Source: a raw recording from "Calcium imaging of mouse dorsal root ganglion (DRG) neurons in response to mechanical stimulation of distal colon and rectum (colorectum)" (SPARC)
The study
Mouse colorectum, spinal nerves and T12 to S1 dorsal root ganglia (DRGs) are kept alive ex vivo at 32–34°C. The authors stimulate the colorectum mechanically and chemically and ask which DRG neurons respond and where they lie.

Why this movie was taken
It is one of many recordings cataloguing responses across ganglia. It shows the L1 DRG of mouse 20200312 (female, 21.7 weeks, zymosan group; the record does not describe that treatment). VGLUT2 neurons express GCaMP6f, brighter when calcium rises. From the file name, the stimulus is probably graded colorectal distension (15 to 60 mmHg); onsets are not recorded. "Lyr1" may mean a focal layer. Top: widefield fluorescence, reduced in size. Bottom: the same field, aligned, showing each spot's rise over baseline relative to its surroundings (white 4%), lightly smoothed; field-wide changes are hidden, and movement, focus shifts or debris can light it up. The 175 frames (0–34.8 s) are one in 12 of 2100, so brief events can be missed. The record's frame rate and pixel size do not fit this file, so timing is uncertain; scale unknown. Few DRG neurons serve the colon, and the movie may be uneventful.

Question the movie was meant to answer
Do any L1 neurons change their calcium signal during colorectal stimulation, and if so which and when?

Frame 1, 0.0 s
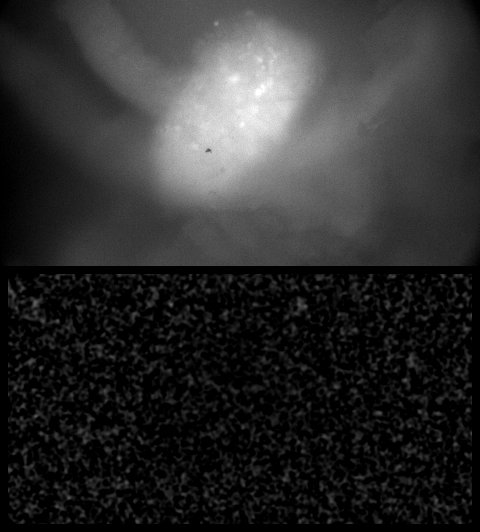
The L1 dorsal root ganglion houses the cell bodies of sensory neurons, each sending one axon branch out to the body and another into the spinal cord. Here it is the bright oval, with dimmer bands beside it that are probably spinal nerve and roots. VGLUT2 marks glutamatergic neurons, which include the vast majority of those serving the mouse colorectum (PMC6513768), so GCaMP6f fills many somata, and their overlapping out-of-focus light probably gives the ganglion its diffuse glow.

When the colorectal wall is stretched, mechanosensitive channels in afferent endings depolarise them. Spikes travel to the ganglion and can invade the soma, where voltage-gated calcium channels open and GCaMP6f brightens. In mice, colonic afferents reach thoracolumbar ganglia through the splanchnic nerves, and they are a small minority among neurons serving skin and muscle, so distension should recruit only scattered cells. Zymosan, if given to the colon, could sensitise them, but this recording alone cannot show that.

At the start, no neuron is clearly firing: the change map is mostly fine speckle, no stronger over the ganglion than outside it. One faint, roughly cell-sized patch near the margin, at the end with the bright cells, could be a neuron slightly above its baseline calcium. The few bright spots themselves are not evidence of firing; they probably reflect high GCaMP expression, raised resting calcium or a superficial position.

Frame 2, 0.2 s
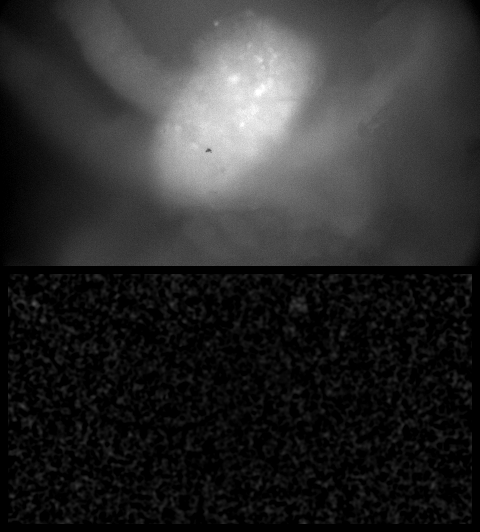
The L1 neurons remain mostly quiet over this interval, with no soma visibly starting to brighten its GCaMP6f signal. The bright cells keep their places and relative brightness, which fits stable expression or steady resting calcium rather than new firing. The speckle in the change map is fainter and rearranged across the whole field, including outside the ganglion, so it is noise rather than neurons falling silent.

The faint patch near the margin, at the end with the bright cells, persists without rising. It could be a neuron holding calcium slightly above its baseline. The ganglion itself has hardly moved, by about a hundredth of a soma's width, which is too little to light this patch by simple sideways motion, though a focus change is harder to exclude and a similarly weak patch lies well outside the ganglion. A quarter of a second or less is also short for a GCaMP6f response to build, so this says little about whether these cells respond to distension.

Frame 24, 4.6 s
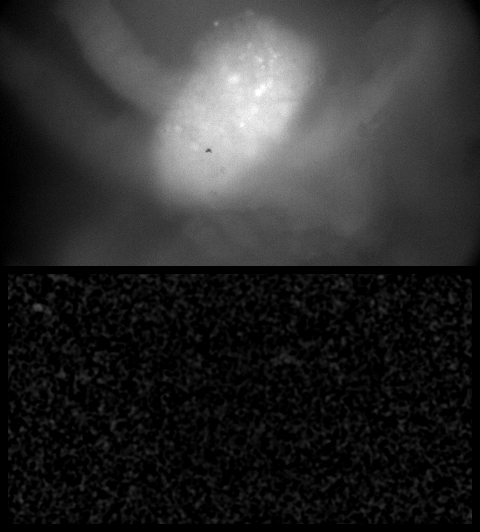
One L1 neuron in the ganglion's interior probably fires two brief bursts in this interval. Its compact, soma-sized spot brightens at 1.6 to 2.4 s and again at 3.2 to 3.8 s in the same place, rising about 2 to 3% each time and sinking back within about a second. In DRG somata a single action potential usually lifts GCaMP6f by more than 3%, and the signal returns within one to two seconds (PMC6513768), so each event could be one or a few spikes.

The patch at the margin near the bright cells holds a weak rise until about 4 s and is lost by 4.6 s. GCaMP6f would fade like this if a low level of firing stopped. The ganglion stays almost still, so edge motion explains it poorly; a deep soma is likelier. The bright cells hold steady.

A stronger spot well outside the ganglion at 4.6 s flickers through much of this period and is probably not neuronal. One tiny spot on the opposite margin lights up near 1.0 s and 2.4 s but not at 1.6 s. It is smaller than the other candidate somata, so it is probably edge jitter or debris, though repeated brief firing cannot be excluded.

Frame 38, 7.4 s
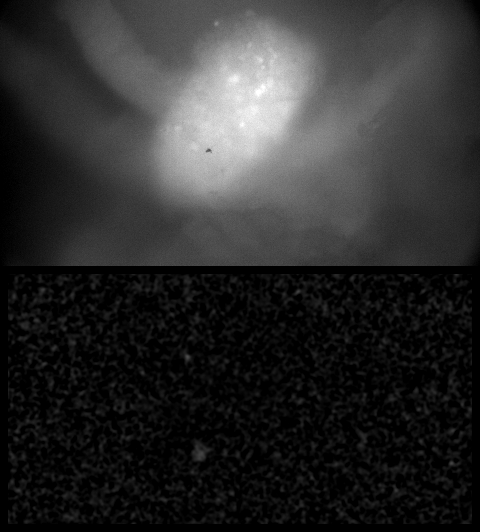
Two neurons in the ganglion now probably raise their calcium within about a second of each other. A diffuse patch near the end opposite the bright cells is faint from about 5.4 s, clear by 6.8 s and held at 7.4 s, while nearby tissue stays at speckle level. Growth in one place over about a second fits GCaMP6f summing calcium from a train of spikes. Its blurred outline, about twice the width of the sharper spots, and roughly 1% rise would suit a soma below the focal plane, diluted by overlying glow.

A smaller, sharper spot at the ganglion's side margin jumps up at 6.0 s, stays through 7.0 s and weakens at 7.4 s. It is about as wide as the interior soma seen firing earlier, so it is probably a small neuron responding briefly.

Both rises come close to a slight lasting shift of the ganglion at about 6 s. That shift is about a hundredth of a soma's width, too small to produce them, but a stimulus tugging the preparation could cause both. The opposite-end site also brightens at 5.5 to 6 s in two other recordings of this ganglion, one with distension and one with shear, which favours a real neuron and perhaps a common stimulus time. The margin patch by the bright cells is gone by about 5.2 s, and the bright cells stay steady.

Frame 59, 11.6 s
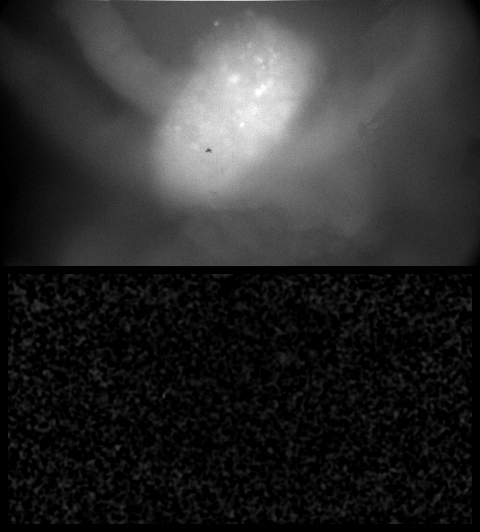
The candidate neuron near the end opposite the bright cells loses its signal: the diffuse patch is weaker at 8.0 s and near the speckle by 8.8 s, then returns faintly and briefly at 9.8 to 10.0 s. If it was a soma, its spike train probably ended, calcium was pumped out or buffered, and a few later spikes raised it once more. A rise and fall within about three seconds fits a short burst. A slowly adapting stretch afferent held under steady distension would usually fire longer, so this looks more like a rapidly adapting, brief or spontaneous response, unless the stimulus was itself brief.

The side-margin neuron behaves similarly: its spot fades after 8 s and recovers weakly at 9 to 10.4 s. The faint place just inside it is a separate site about three soma widths away, slightly raised from 7.6 to 10.2 s, so it may be a second neuron with sparse firing rather than jitter of one edge. All three are quiet by 11.6 s, after the ganglion eases back at about 10.6 s from its small shift. Only a weak patch beside the bright cells flickers near 11.6 s. The bright cells hold steady, and no broad recruitment is visible.

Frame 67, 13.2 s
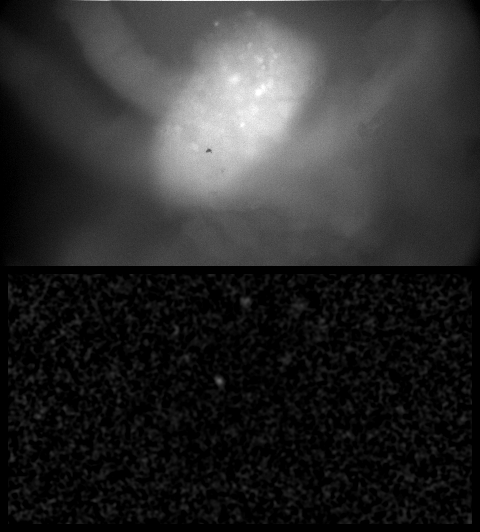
At least two L1 neurons now probably begin to fire together. A compact, soma-sized spot in the ganglion's interior is absent at 12.6 s, faint at 13.0 s and clearly brighter at 13.2 s, as GCaMP6f would look while spikes add calcium. It is the same site that flashed near 2 and 3.4 s, so a neuron that fires intermittently is likely. A second spot near the end with the bright cells appears at 12.8 to 13.0 s and holds, and a more diffuse patch begins to form near that end's margin, where a weak rise was present in the opening seconds.

Near-synchronous onset in separated cells suggests a shared input, and scattered cells are what colonic distension should recruit, but no stimulus onset is recorded here. The ganglion shifts slightly at about 12.2 s, and it does so at nearly the same point in a second distension recording, so the shift may mark a programmed stimulus. It covers only a few hundredths of a soma's width and comes about half a second before the rises, so sideways motion does not produce the interior spot.

A weak patch beside the bright cells, present since 11.6 s, flickers without growing, so it is not a clear response.

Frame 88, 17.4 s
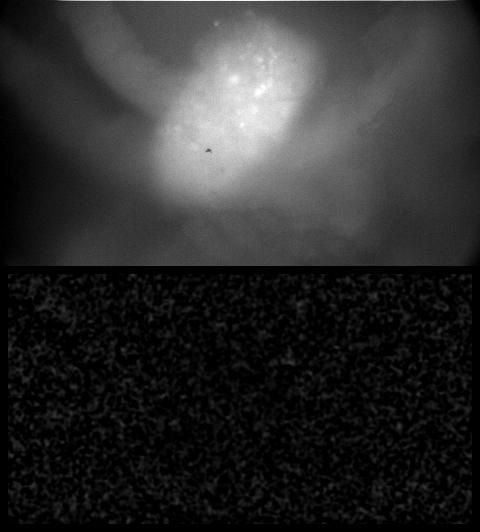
One L1 neuron near the ganglion's margin, at the end with the bright cells, now gives the most sustained candidate response so far. The diffuse patch that was barely visible at 13.2 s strengthens by 14.0 s, stays raised to about 16.8 s and is nearly gone at 17.4 s. GCaMP6f returns to baseline in DRG somata within one to two seconds (PMC6513768), so a signal lasting over three seconds suggests continuing spikes, with the final drop marking their end. A stretch-sensitive afferent could fire this way, but so could a spontaneous burst. The ganglion is slightly displaced from about 12.2 to 17.2 s, nearly the same period, so stimulus and motion are both possible links; the sideways shift alone is too small to make the patch.

The interior neuron flashes three times rather than once: near 13.2 s, at 14.8 to 15.2 s and at 16.2 to 16.8 s, always in the same place and each rise ending within about a second. That suggests a neuron giving single spikes or short bursts at intervals of about 1.5 s while the marginal neuron fires steadily. Their companion near the bright-cell end fades after 13.8 s with a weak tail to about 15 s. The patch beside the bright cells still only flickers.

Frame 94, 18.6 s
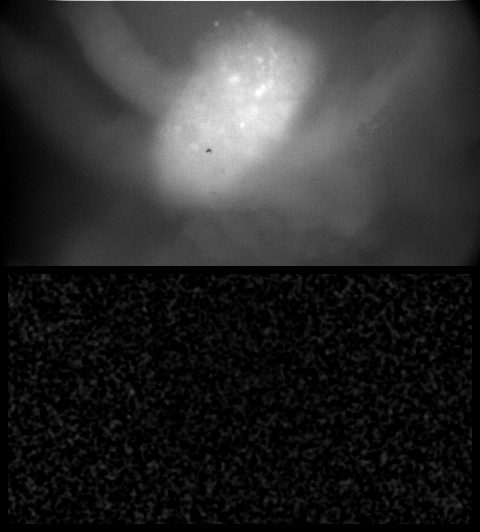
The L1 ganglion returns to quiet as its most sustained candidate neuron, near the margin at the bright-cell end, finishes its decline. The signal stays faintly visible through about 18.0 s and is lost in the speckle from 18.2 s. This makes the whole episode roughly five seconds long. The fall takes about one and a half seconds from its last strong point near 16.8 s, which is what GCaMP6f clearance alone would give if firing simply stopped, as pumps and mitochondria brought calcium back to baseline. The ganglion eases back from its small displacement over the same steps, from about 17.2 s, so an input ending then could account for both.

No other neuron takes over. A thin glint at the ganglion's side margin, seen weakly from 17.6 to 18.2 s, is smaller than the candidate somata and fits edge movement or debris. The bright cells hold steady, and there is no group recruitment.

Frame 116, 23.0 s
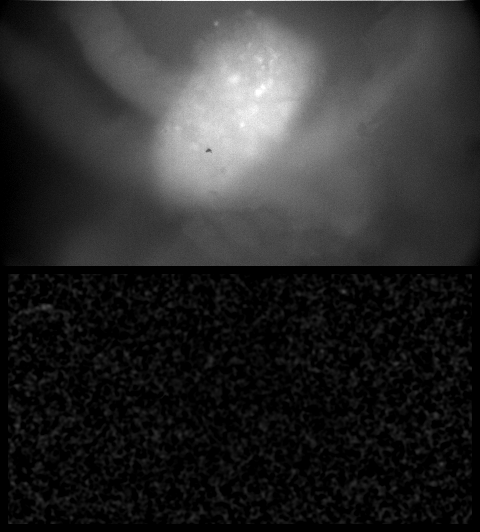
The intermittent neuron in the L1 ganglion's interior fires again in three brief, separate bursts. Its compact, soma-sized spot brightens at 19.2 to 19.6 s, at 21.0 to 21.4 s and most strongly at 22.0 to 22.8 s, in the same place as before, and is gone by 23.0 s. Each GCaMP6f rise lasts less than about a second, as one or a few spikes could produce before calcium is cleared. Recurrence at one site over several successive frames each time makes noise or passing debris unlikely, and the ganglion moves far too little to produce it. Bursts spaced by 1.2 to 1.8 s suit intermittent or slow, irregular firing better than a strong steady discharge. Whether a stimulus drives them is unknown, although a slight shift of the ganglion near 18.6 s comes just before the first.

The marginal neuron followed earlier does not resume. A second interior site, weakly raised around 8 to 10 s, begins to rise again at about 22.8 s. A thin arc at 23.0 s lies well outside the ganglion, across dim tissue, and its shape suggests a shifting edge rather than a soma. No group recruitment is visible.

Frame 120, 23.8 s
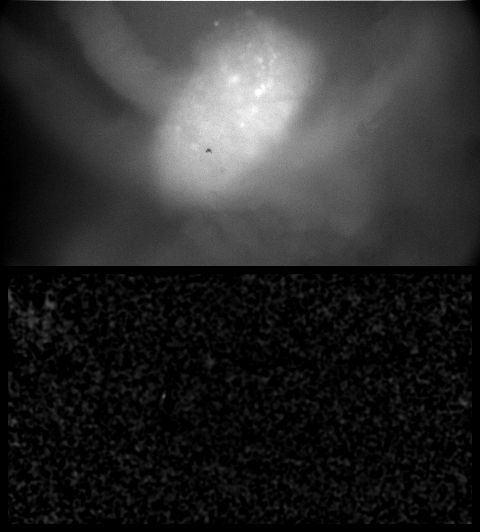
One L1 neuron in the interior, near the bright cells, holds slightly raised calcium, while the strongest changes over this interval look more like tissue movement. Its weak, soma-sized patch stays about 0.6% above baseline throughout, without a transient, which sparse continuing spikes or a slow drift could both give.

Across the dim tissue outside the ganglion, the arc seen at 23.0 s breaks up by 23.4 s, and a broad, ragged patch replaces it at 23.6 to 23.8 s. DRG cell bodies sit within the ganglion, and axonal calcium should follow a fibre rather than change outline this way. That tissue shifts sideways near 23.8 s while the ganglion itself hardly moves, so drifting tissue is the likelier cause.

At the ganglion's side margin, a glint narrower than a soma appears at 23.6 s and sharpens at 23.8 s, where a small dark speck seen at 23.0 s is no longer clear. Debris uncovering tissue fits better than a spike burst. The bright cells are steady, and nothing marks a broad response.

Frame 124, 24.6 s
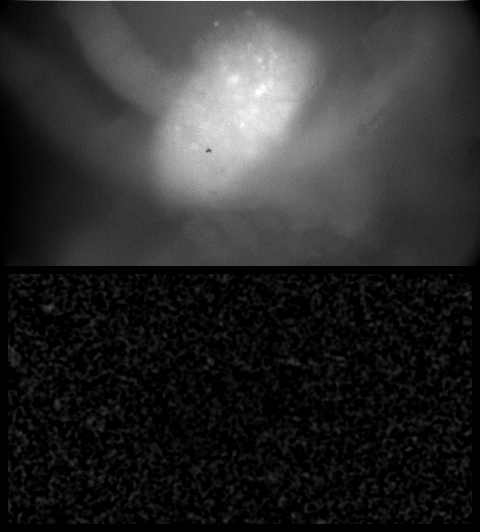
The L1 ganglion settles back toward quiet, with no neuron newly recruited. The narrow glint at its side margin weakens at 24.0 s and is gone by 24.2 s, and the ragged patch in the dim tissue outside fades over the same two steps. Two unrelated sites, one of them without cell bodies, losing signal together supports the earlier view that tissue outside shifted briefly and debris or an edge moved with it. GCaMP6f could fall this fast after a few spikes, but a soma-sized source would be expected.

The interior neuron suspected of slightly raised calcium is hard to see against the speckle, but its average signal stays about 0.6% above baseline through 24.6 s, so it does not share the fall at the two moving sites. Low, sparse firing would fit, though slow focus drift could also hold such a level. Faint short streaks at the opposite margin and just beyond it at 24.6 s look more like edge jitter than somata. The bright cells hold steady, so nothing marks a broad response.

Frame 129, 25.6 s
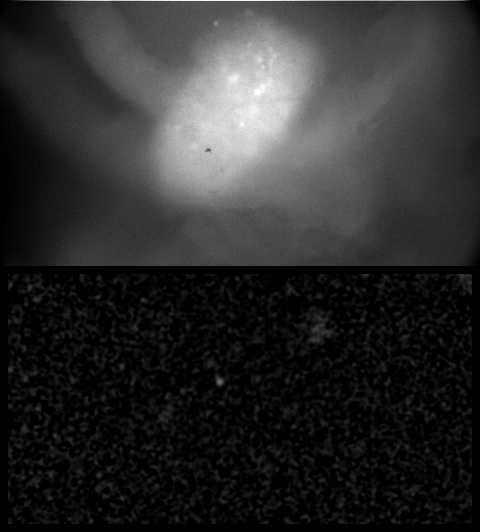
The intermittent neuron in the L1 interior starts to fire again just as the whole ganglion jumps. Its compact, soma-sized spot emerges at 25.2 to 25.4 s and strengthens by 25.6 s, as GCaMP6f would while spikes sum calcium. The ganglion shifts abruptly at 25.2 s, by less than a tenth of a soma's width, and a second distension recording of this ganglion jumps at almost the same point. A programmed stimulus, perhaps a strong distension step pulling on the nerves, could move the tissue and excite the neuron together. The shift cannot create this spot by itself, since the tissue around it is too even in brightness.

A broader patch appears at the margin by the bright-cell end over the same steps. It is about three times as wide as the interior spot and lies apart from the margin site that was active from 13 to 18 s, so a displaced edge is likelier than a returning neuron. One far corner outside the ganglion also brightens, which fits movement, and a tiny glint at the side margin, present from 25.0 to 25.4 s, is lost by 25.6 s. The bright cells stay steady.

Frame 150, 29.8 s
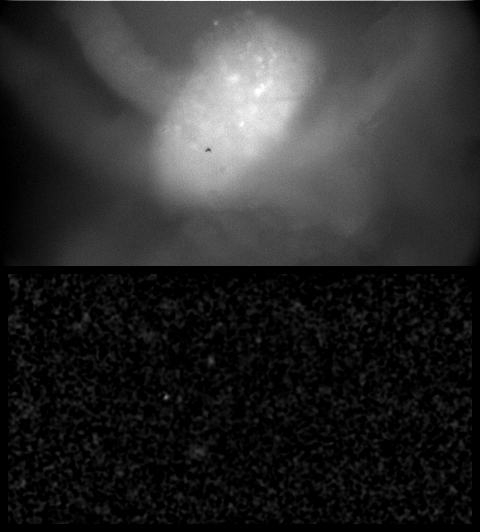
The intermittent L1 neuron in the ganglion's interior now gives the movie's clearest calcium transient. Its compact spot strengthens from 25.6 s, peaks at about 26.8 s at roughly 3% in the smoothed map, about twice its earlier flashes, drops sharply by 27.6 s and is gone by 28.4 s. That fits a denser spike train whose calcium summed without returning to baseline, then stopped as GCaMP6f cleared. The ganglion stays displaced to the end of this interval, so the fall is not the tissue moving back; a stimulus still held would mean the neuron adapted.

The broad patch at the bright-cell end's margin peaks earlier and is weak by 27.0 s, while another diffuse patch on the opposite side margin lasts through about 27.6 s. Both are broad, weak and at edges, so movement remains as likely as deep somata.

The second interior neuron, a separate soma-sized site, rises again from 27.6 s and is strongest near 29 s. The margin neuron at the bright-cell end, active from 13 to 18 s, returns weakly around 28.6 s and 29.6 s. By 29.4 to 29.8 s a faint patch also returns at the site toward the opposite end that was active near 7 s. The side-margin glint is smaller than a soma and probably debris or edge movement.

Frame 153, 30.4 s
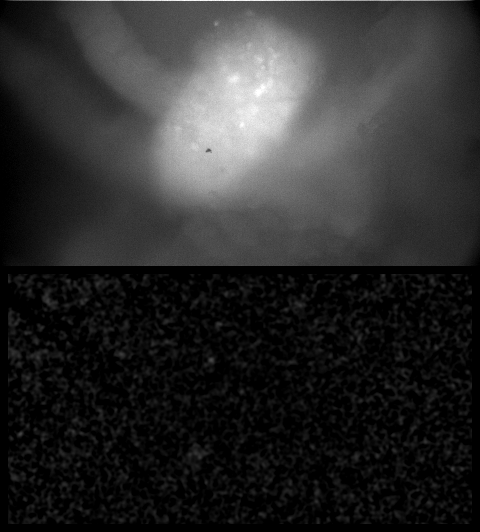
Two L1 neurons hold slightly raised calcium while the whole ganglion moves around them. The second interior spot, already raised before this interval, stays in place at declining strength through 30.4 s, and the diffuse patch toward the end opposite the bright cells is a little clearer at 30.0 to 30.2 s, then begins to weaken. Sparse, continuing spikes could keep GCaMP6f this slightly elevated without the sharp rise and fall of the earlier interior transient.

The ganglion jumps back at 30.0 s by about the distance it had moved near 25.2 s. With that jump a thin streak appears along a fine dark line on the ganglion, with a faint patch near the bright cells, while the nerve-like band outside also changes at its edge. The streak and patch vanish by 30.4 s, but both candidates persist across the jump, so it does not create them. If the two jumps mark the start and end of a stimulus, these neurons were active near its end. The side-margin glint fades and is gone by 30.4 s, which still suits debris or edge movement. No wider recruitment follows.

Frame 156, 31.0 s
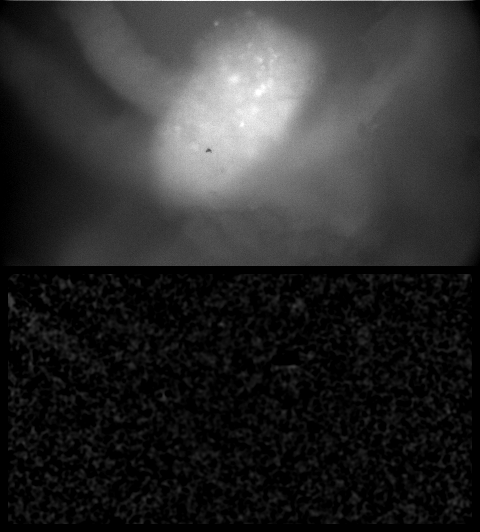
The two L1 neurons suspected of slightly raised calcium both lose signal, so any sparse firing probably slows or stops here. The second interior spot is weaker at 30.6 s and hard to separate from the speckle by 30.8 s, with a low average remaining to 31.0 s, while the diffuse patch toward the opposite end fades over the same steps and is barely separable by 31.0 s. GCaMP6f clearing after the last spikes could produce both declines, which begin soon after the ganglion has moved back.

Tissue movement continues outside and along one line. A streak paired with a dark strip forms along the fine dark line on the ganglion by 31.0 s, and the dim band outside brightens along its length from 30.8 s, although the ganglion as a whole now stays in place.

The margin neuron at the bright-cell end is faintly raised from 30.6 to 31.0 s, at about the level of its brief return before the ganglion moved back, so low-rate firing there is possible. A faint side-margin mark also appears, still smaller than a soma. Nothing suggests broad group recruitment.

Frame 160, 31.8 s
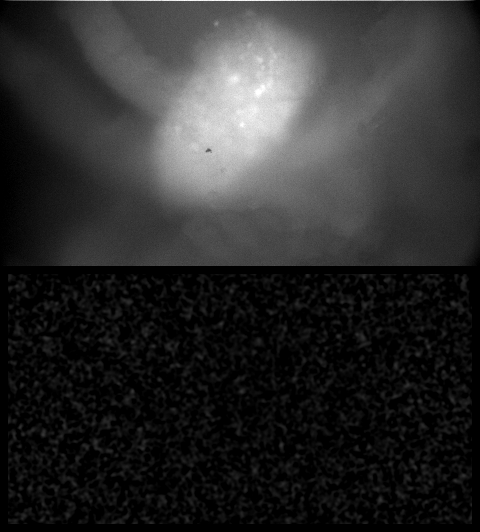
The L1 ganglion returns to quiet as the tissue settles, and no neuron is newly recruited. The streak along the fine dark line weakens at 31.2 s and is essentially gone by 31.4 s, while the brightening of the dim band outside fades over the same steps. Sites with and without cell bodies recovering together fit a brief shift of tissue or focus, not calcium being cleared from particular neurons.

The margin neuron at the bright-cell end does not recover a clear signal: its faint patch weakens after 31.0 s and only flickers near the speckle through 31.8 s. Sparse last spikes or a small shift could both give this. The side-margin glint is gone by 31.4 s too, which again suits edge movement. A faint dot over one bright cell at 31.4 and 31.8 s is no stronger than marks outside the ganglion, so it is not evidence of spikes. The bright cells stay steady and show no response.

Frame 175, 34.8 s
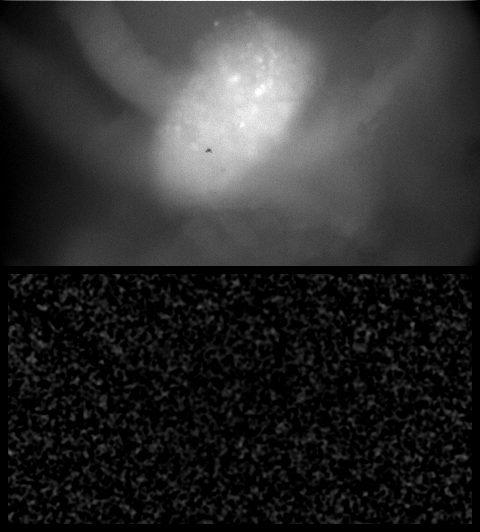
One L1 neuron inside the ganglion, toward a side margin, probably fires a brief burst, giving one of the cleaner candidate transients of the movie. Its compact, round spot is just starting at 32.8 s, clear at 33.2 and 33.8 s in the same place, and gone by 34.4 to 34.6 s. GCaMP6f would behave this way if a few spikes opened somatic calcium channels and the calcium was then pumped out and buffered. It lies about six soma widths from the interior neuron that peaked near 26.8 s, so it is a different cell. The same site also brightens in two other recordings of this ganglion, which makes a drifting particle unlikely. No streak or edge change accompanies it, and the ganglion last jumped about three seconds earlier, so the burst looks spontaneous or delayed rather than driven by that movement.

Faint marks near the bright cells flicker at 32.4 to 32.8 s without growing. Noise rises field-wide at 34.8 s and could hide weak activity.

The recording ends with scattered, short candidate bursts and no broad recruitment. Without stimulus times, none can be firmly tied to distension.

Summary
The L1 ganglion houses sensory somata whose axons carry spikes from body tissues to the spinal cord. When spikes invade a VGLUT2 soma, calcium enters and GCaMP6f brightens; clearance dims it again. Most of the ganglion stayed steady, including the brightest cells, whose glow probably reflects expression or resting calcium.

Against that background, about six small sites changed weakly (about 1–3% in the smoothed map). One interior neuron fired repeatedly: brief flashes near 2.0, 3.4, 13.2, 15.0, 16.4, 19.4, 21.2 and 22.4 s, then a larger transient from 25.2 to 28.2 s, peaking near 26.8 s. A diffuse site toward the end opposite the bright cells rose at 5.4–8.4 s and weakly at 9.8 and 29.4–30.8 s, and a side-margin spot at 5.8–8.2 s and about 10 s. A spot near the bright-cell end rose at 12.8 s, and a margin patch there was raised at 0–4.8 s, 13–18 s and briefly at 28.4–31 s. A second interior site was slightly raised at 7.6–10.2, 22.8–26 and 27.6–31 s, and another neuron fired at 32.8–34.2 s. The ganglion shifted slightly near 6, 12.2 and 18.6 s, then jumped at 25.2 s and back at 30.0 s, always by less than a tenth of a soma's width. No broad recruitment followed.

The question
The movie answers this partly. A few L1 neurons probably changed their calcium signal. The best evidence is the interior neuron, whose rises are too large and too local for the measured sideways motion, and the compact spot at 32.8–34.2 s. Both sites, and the one toward the opposite end, also light up in other recordings of this ganglion, as real somata should.

Stimulus onsets are not recorded, but the movement may stand in for them. A second distension recording at another focal depth shifts at nearly the same times (about 6.2, 12.6, 25.6 and back at 30.4 s), as a programmed stimulus would cause. Steps of 5 s at 15, 30, 45 and 60 mmHg, used in a related preparation (PMC6513768), would fit shifts near 6, 12.2, 18.6 and 25.2 s. On that guess the opposite-end and side-margin sites began near the first step, the interior neuron gave three flashes in each of the next two and its strongest burst at the last. The interior neuron also fired before 6 s and was silent in the first step, and its site followed a different time course in the second recording, so a stimulus-driven response remains unproven. Frames at 11.6, 18.6 and 31.8 s show the mostly quiet ganglion. Sparse, deep or very brief responses could have been missed.

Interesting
1. One interior neuron fired in repeated short bursts, about 1.2–1.8 s apart within each group. Its repeats at one site are well supported; their cause is not. They could be weak stimulus-driven firing, since colorectal afferents give only a few spikes near threshold (PMC6513768), or ongoing activity from irritated, cut or sensitised axons. Lidocaine on the nerve, which silenced spontaneous DRG firing in an inflammatory pain model (PMC11017743), would separate incoming spikes from activity arising in the ganglion.

2. The strongest burst began with the ganglion's largest jump. A strong distension could excite the neuron and tug the tissue together, or the tug could excite axons directly. Confidence is low, because there was one such jump. Recording colonic pressure with the images, and pulling gently on the nerve without distension, with a calcium-insensitive reference fluorophore, would test this. In mice, removing T13–L1 ganglia reduced pain responses to distal colonic distension but not to rectal distension (PMC9475039), so distending each region separately would show which one could drive these L1 cells.

3. The brightest cells never changed visibly. They may have high GCaMP expression, high resting calcium or autofluorescence, or simply not serve the stimulated tissue. Confidence in their steadiness is fairly high, in its cause low. Nerve stimulation or high potassium would show whether they can respond, and unlabelled littermates would reveal autofluorescence.

